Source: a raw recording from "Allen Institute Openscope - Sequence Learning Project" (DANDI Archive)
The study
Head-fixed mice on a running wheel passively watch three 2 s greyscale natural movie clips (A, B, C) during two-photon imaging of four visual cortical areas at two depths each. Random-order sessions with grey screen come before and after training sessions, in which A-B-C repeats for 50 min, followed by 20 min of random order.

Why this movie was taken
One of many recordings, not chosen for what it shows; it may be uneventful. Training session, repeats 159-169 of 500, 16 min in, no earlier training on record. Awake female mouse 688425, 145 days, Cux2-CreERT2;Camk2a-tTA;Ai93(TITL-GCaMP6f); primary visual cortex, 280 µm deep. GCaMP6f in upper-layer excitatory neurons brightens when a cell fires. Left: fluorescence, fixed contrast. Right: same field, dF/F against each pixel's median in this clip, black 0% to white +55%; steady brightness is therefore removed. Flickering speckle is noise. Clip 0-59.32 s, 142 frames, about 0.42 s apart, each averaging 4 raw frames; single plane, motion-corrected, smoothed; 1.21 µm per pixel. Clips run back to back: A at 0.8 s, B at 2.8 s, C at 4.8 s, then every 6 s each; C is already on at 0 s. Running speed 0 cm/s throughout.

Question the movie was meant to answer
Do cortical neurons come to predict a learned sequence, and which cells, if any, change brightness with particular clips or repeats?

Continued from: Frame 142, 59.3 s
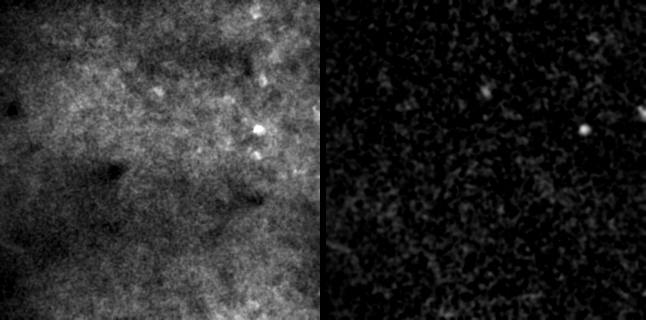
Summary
Upper-layer excitatory neurons of primary visual cortex combine thalamic drive relayed through layer 4 with recurrent and feedback input, while inhibition is thought to keep firing sparse. GCaMP6f reports their spikes with a lag. In this stationary mouse, activity passed among small, scattered ensembles, usually lasting from under half a second to about two seconds. Late B recruited a group at 4.2-4.6 s, then C engaged other cells by 5.9 s. The broadest activity ran from the end of B through C at 16.8-18.9 s: a shared burst at 17.7 s broke up by 18.1 s and gave way to nearby lower-right cells at 18.5 s. Late A recruited a larger set at 26.5 s. Firing almost stopped from 33.7 to 35.3 s, recovered within 1.3 s, and then stayed mostly sparse, with brief activity such as C's early ensemble at 47.1-47.5 s and the flare at 48.8 s. A right-hand cell and a right-edge structure stood out at the end, 0.5 s into C. The repeating clips bias firing weakly; internal state, adaptation and chance probably contribute.

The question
The movie answers partly which cells change, and does not show whether they predict. Clip time explains about 12% of the variance at active sites, against 9% when passes are shifted at random. The clearest case is a central neuron that fired 1.6-2.0 s into each of the first six A clips (about 17-47% dF/F) and in none of the last four; its locking exceeds chance even allowing for all sites tested. Weaker candidates are a left-central cell that fired on four passes and only in B, an inner upper-right cell 0.7-1.0 s into B on five, and an outer upper-right cell around several B-to-C switches. Many apparent repeats were different neighbours: the central pairs at 0.0, 5.5 and 26.5 s, the far-left cells of late A, and the two right-hand cells that are bright at rest. Field brightness rose within B. It did so too in one-minute recordings of the same field the next day and, three days earlier, in random order while the mouse ran, where C could not be foreseen. This favours B's images over anticipation of C. In those recordings the late-A site showed no reliable late-A response. Testing prediction needs omissions and many repeats of the same cells before and after training.

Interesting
First, nearly the whole visible population fell quiet around 34-35 s and then recovered, and the late-A neuron's responses stopped on the same side of that lull. This could mark a change in arousal or inhibition without any change in running; the coincidence may be chance. Resting-bright cells stayed sharp and in place, so a focus shift is unlikely, though single spikes often go undetected in this line (PMC8060029). In other work V1 movie responses keep their timing across weeks but vary in strength (PMC8397750), which could resemble this dropout. Pupil tracking and all 500 repeats would test it.

Second, lower-right neurons within a patch of roughly 100 µm exchanged activity within 0.4 s (18.1-18.5 s). They may prefer different image features, or local inhibition may enforce turn-taking. The exchange is clear, the mechanism a guess. Averaging all 500 repeats, mapping receptive fields and silencing interneurons would separate these.

Third, a thin, branched process lit up at the end of A at 38.7 s, peaked in early B and was gone by 41.2 s; it brightened weakly again at the 56.8 s A-to-B switch. It is probably a dendrite, carrying either backpropagating spikes or a local calcium event; confidence is low to moderate. Faster multi-plane imaging of the process with its parent soma would show whether the soma fired first.

